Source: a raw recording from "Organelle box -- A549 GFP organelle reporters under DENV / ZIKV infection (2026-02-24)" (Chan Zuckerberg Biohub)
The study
Live A549 human lung adenocarcinoma cells, each well carrying one GFP-tagged organelle marker, were imaged in 3D every 6 h on a spinning-disk confocal in two uninfected wells, one Dengue-virus well and one Zika-virus well. Filming began a few hours after virus was added to the infected wells; the dose is not given.

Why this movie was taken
It is one of 18 uninfected control fields for this marker, from well B1, for comparison with infected fields; it was not chosen for any event. Left: GFP-tagged MAP4, a microtubule marker, as a maximum projection that may not span the cells' whole depth, reduced in size, with gamma 0.7; the brightest parts can saturate. Right: label-free phase of the same field, one plane, reconstructed from brightfield. Both panels are grey. There are 4 frames, at 0, 6, 12 and 18 h after the first; 0.352 µm per pixel. Contrast is fixed, with no correction for bleaching, drift or focus. Cells can move, divide or detach unseen between frames. Fields of one well may overlap and are not independent replicates.

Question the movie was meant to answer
Without virus, what do the MAP4-labelled microtubules and the cells' shape, number and position look like over 18 h, and does anything change?

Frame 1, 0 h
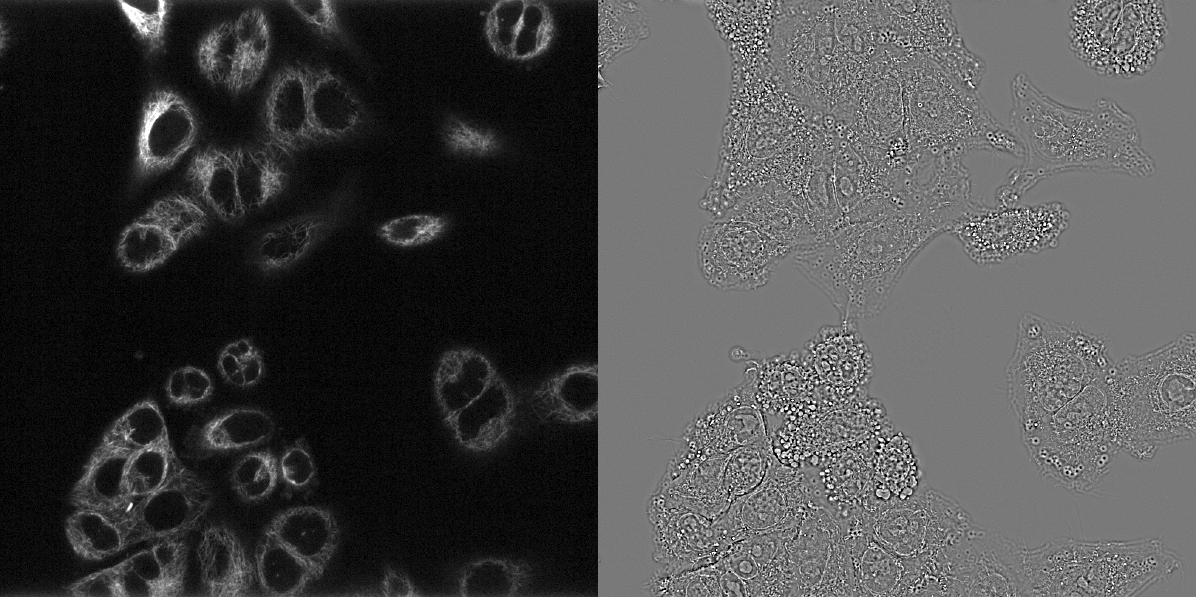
These A549 cells are lung carcinoma cells that grow as loosely cohesive epithelial islands, crawl, and in culture typically divide about once a day. MAP4 binds along the microtubule lattice and favours its assembly, and in other cells the mitotic kinase CDK1-cyclin B phosphorylates MAP4, which weakens that binding (reviewed in PMC7479186). GFP-MAP4 therefore reports microtubule organisation, though signal strength also depends on how much tagged protein each cell makes. This uninfected well sets the baseline: any change over 18 h comes from growth, crowding or imaging, not from virus.

At the start, most cells are in interphase. Their microtubules form basket-like meshes around unlabelled nuclei, with separate filaments fraying into the cytoplasm, and I see no clear spindle. Several nuclei sit in pairs divided by a thin microtubule-rich partition. In the clearest pairs phase shows a cell border along it, so these are two apposed cells, perhaps sisters, rather than one binucleate cell; other pairs stay ambiguous. One small cell's dark interior is split into several compartments, perhaps a lobed or fragmented nucleus. A short, intense rod in the lower island might be a midbody left from division.

Phase shows two islands joined only by a thin process, with spread cells around open substrate; cells cover about 54% of the field. Compact, highly granular cells cluster at the lower island's tip, possibly stressed. Thin lamellae extend well beyond the labelled mesh; the projection may miss their microtubules, so their darkness does not show absence.

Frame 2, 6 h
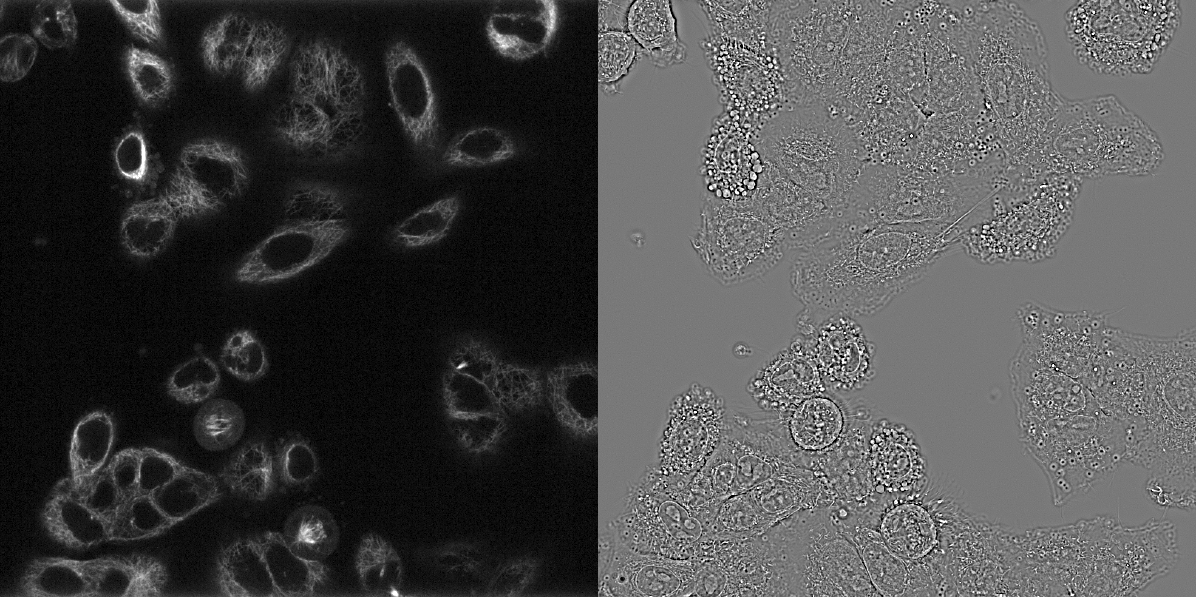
This uninfected culture is cycling. Two cells in the lower island have rounded up to about 18 µm across, one ringed by fine fibres that probably keep it anchored. Each has replaced its interphase basket with a compact spindle in an even GFP-MAP4 haze that no longer spares a nucleus. This fits nuclear envelope breakdown, with freed tubulin building the spindle and much MAP4 released into the cytosol, probably by mitotic phosphorylation. Phase shows a column of dense material across each spindle's middle, as expected if chromosomes are at or near the metaphase plate.

Other divisions probably finished unseen since 0 h. Where two right-hand cells lay there are now four nuclei with interphase meshes, and an intense rod marks the border between two of them, probably a midbody; a similar rod shows at the lower edge, and the earlier rod is gone. Two rounded cells with partial meshes also touch in the upper corner, perhaps new daughters.

Elsewhere cells have spread, covering about 65% of the field, and one is now elongated with microtubules along its axis. At the upper island's edge, a compact, strongly labelled cell is studded with globules. They contain faint GFP-MAP4, so they are probably cytoplasm-filled blebs rather than storage vesicles. Blebbing accompanies spreading, migration and cytokinesis as well as apoptosis (PMC6391022), so it need not mean death; this may be the bright cell seen earlier, contracted. The multi-compartment cell survives, so that shape is not a brief terminal stage.

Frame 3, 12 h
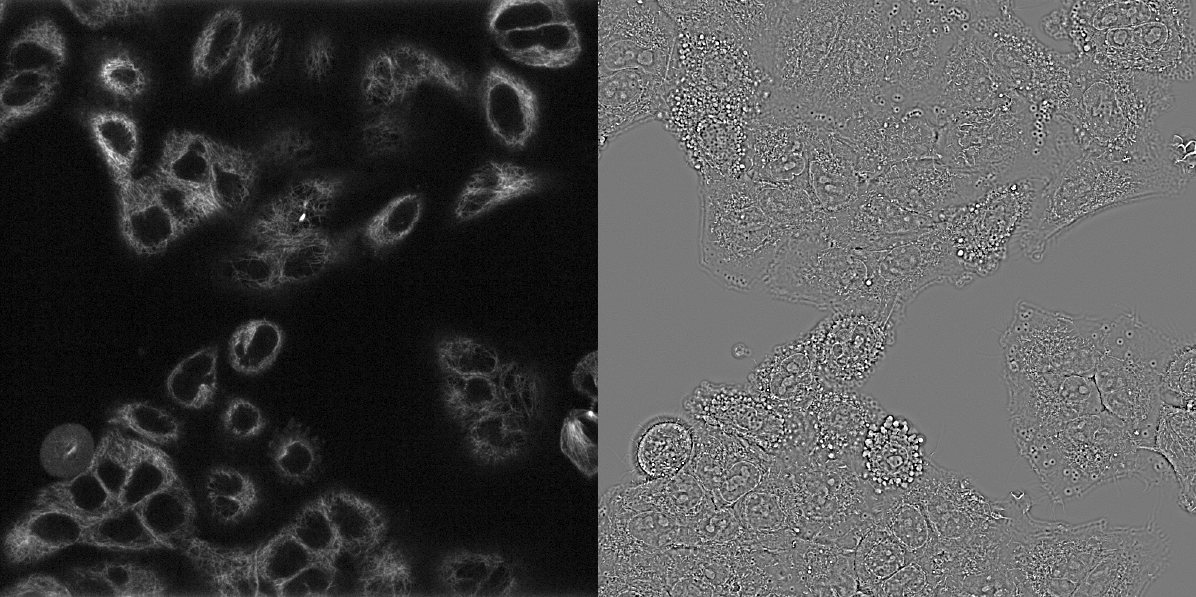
The culture keeps cycling, and a late cytokinesis is now caught. At the right edge two cells that have not fully spread meet at a narrow waist holding an intense MAP4 spot, probably the midbody, cut by the field border. Both already carry interphase-like microtubules, strongly bundled in one, so the array returns before the bridge is cut. Another cell has entered mitosis at the lower island's edge, round in phase, with a short spindle in MAP4 haze.

Both cells that were in mitosis at 6 h are no longer rounded, and cells with interphase meshes occupy their places. The simplest reading is that the spindles disassembled and daughters respread, although six-hour gaps hide the divisions. The four right-hand cells persist as flattened interphase cells, their rod gone as expected of a transient midbody. Where the elongated cell lay, two adjoining nuclei sit in a looser mesh, possibly its daughters; an intense rod nearby could be another midbody.

Cells have also spread and migrated until about 74% of the field is covered, so the upper island now meets the corner cells and its link to the lower one has broadened. The blebbing cell at the upper island's edge probably survived, as a less globular cell nearby has an ordinary mesh. In the lower island another compact cell is ringed by globules that also hold faint MAP4, yet keeps its perinuclear basket, so blebbing here does not by itself indicate death.

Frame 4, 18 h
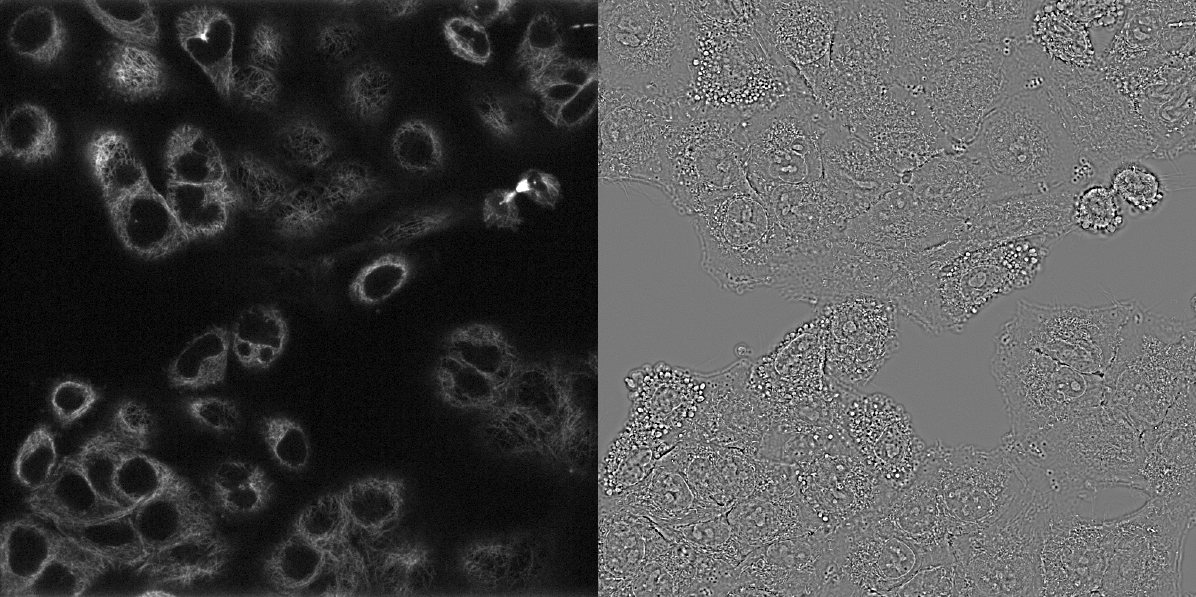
The uninfected culture is still dividing. At the upper island's right edge, two small rounded cells lie side by side, joined by an intense MAP4-labelled bridge. This fits late telophase, when central-spindle microtubules are compacted by the closing furrow into the midbody (known in other cells, PMC4821246). Microtubule meshes are already visible in both daughters, though they have not respread and their surfaces are studded with globules. A second probable midbody lies in the upper corner, where two thin, intense segments line up end to end with a narrow dark gap, as expected of midbody arms. Both support reading earlier intense rods as midbodies, including the central one, now gone.

The rounded mitotic cell from 12 h is gone. Two compact, granular cells with interphase baskets lie near its place, possibly its daughters, though a granular neighbour already stood beside it. The bleb-covered cell in the lower island has probably survived, as a flatter granular cell with an intact basket lies there.

Cells have spread over about 83% of the field, and the right-hand group joins the lower island, leaving a small gap. Some nuclei are indented or compartmented by microtubule-rich clefts, so irregular nuclear outlines occur without virus; in one heart-shaped nucleus microtubules converge on an intense focus in the notch, probably the centrosome. Overall, division, spreading and crowding changed this field over 18 h, without general microtubule loss.

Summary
Uninfected A549 cells remodel their microtubules as they divide, crawl and spread. In interphase, GFP-MAP4 binds a mesh surrounding the nucleus. At mitosis the mesh gives way to a spindle, and much MAP4 enters the cytosol, probably through mitotic phosphorylation known from other cells (PMC7479186).

At 0 h most labelled cells had interphase meshes, and two islands were joined only by a thin process. By 6 h two cells in the lower island had rounded up with spindles, probably near metaphase, in MAP4 haze, and two right-hand cells had been replaced by four nuclei with a midbody-like rod between two of them. At 12 h interphase cells occupied the former mitotic sites, another cell had rounded, and a pair at the right edge was joined by a probable midbody. At 18 h two small daughters beside the upper island shared an intense bridge, the clearest cytokinesis, and another probable midbody lay in the upper corner. Bridged daughters at 12 and 18 h already had meshes. Cell cover rose from about 54 to 65, 74 and 83% of the field. Compact granular or blebbing cells persisted with intact microtubules.

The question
Partly answered. Without virus, interphase meshes persist in all four frames with no general loss or collapse, although individual cells change shape and array. Division is seen or implied in every interval, and spreading and crowding progressively close the gaps. Nuclei counted by eye rose from roughly 40 to 60; this is approximate, since nuclei overlap or are weakly labelled, and cells crossing the field edges add an unknown share. Six-hour gaps hide most divisions and any deaths. Meshes in the upper island look dimmer at 12 and 18 h, but total GFP above background did not fall, so spreading, expression or focus may explain this better than bleaching. One field sets no normal range and cannot show a viral effect.

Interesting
1. Microtubule-rich clefts indent or partition several nuclei, notably in a small cell at the lower island's tip at 0 h and a similar cell there at later times. These may be lobed nuclei, micronuclei or multinucleate cells. The clefts are clear; their cause and that cell's continuity are uncertain. DNA and lamin labels with faster 3D imaging would distinguish these, and brief nocodazole would test whether microtubules maintain the clefts.

2. Some compact granular cells are probably blebbing. Their globules coincide with faint GFP-MAP4, as expected of cytoplasm-filled blebs but not of lipid droplets or lamellar bodies, which A549 cells form mainly in long, slow-growing culture (PMC5085087). I am moderately confident for the clearest cells at 6, 12 and 18 h; another granular cell at 0 h showed no such match, so it may be storing lipid. Likely daughters are also globular, so blebbing may accompany respreading after division. Membrane and lipid dyes, a death reporter and minute-scale tracking would test this.

3. Daughters regain meshes while still rounded and bridged, suggesting MAP4 rebinds before respreading. I am moderately confident of the order, seen in one clear pair and one cut by the field edge. Minute-scale imaging with a tubulin label, and a phosphorylation-resistant MAP4, would test whether dephosphorylation sets the timing.

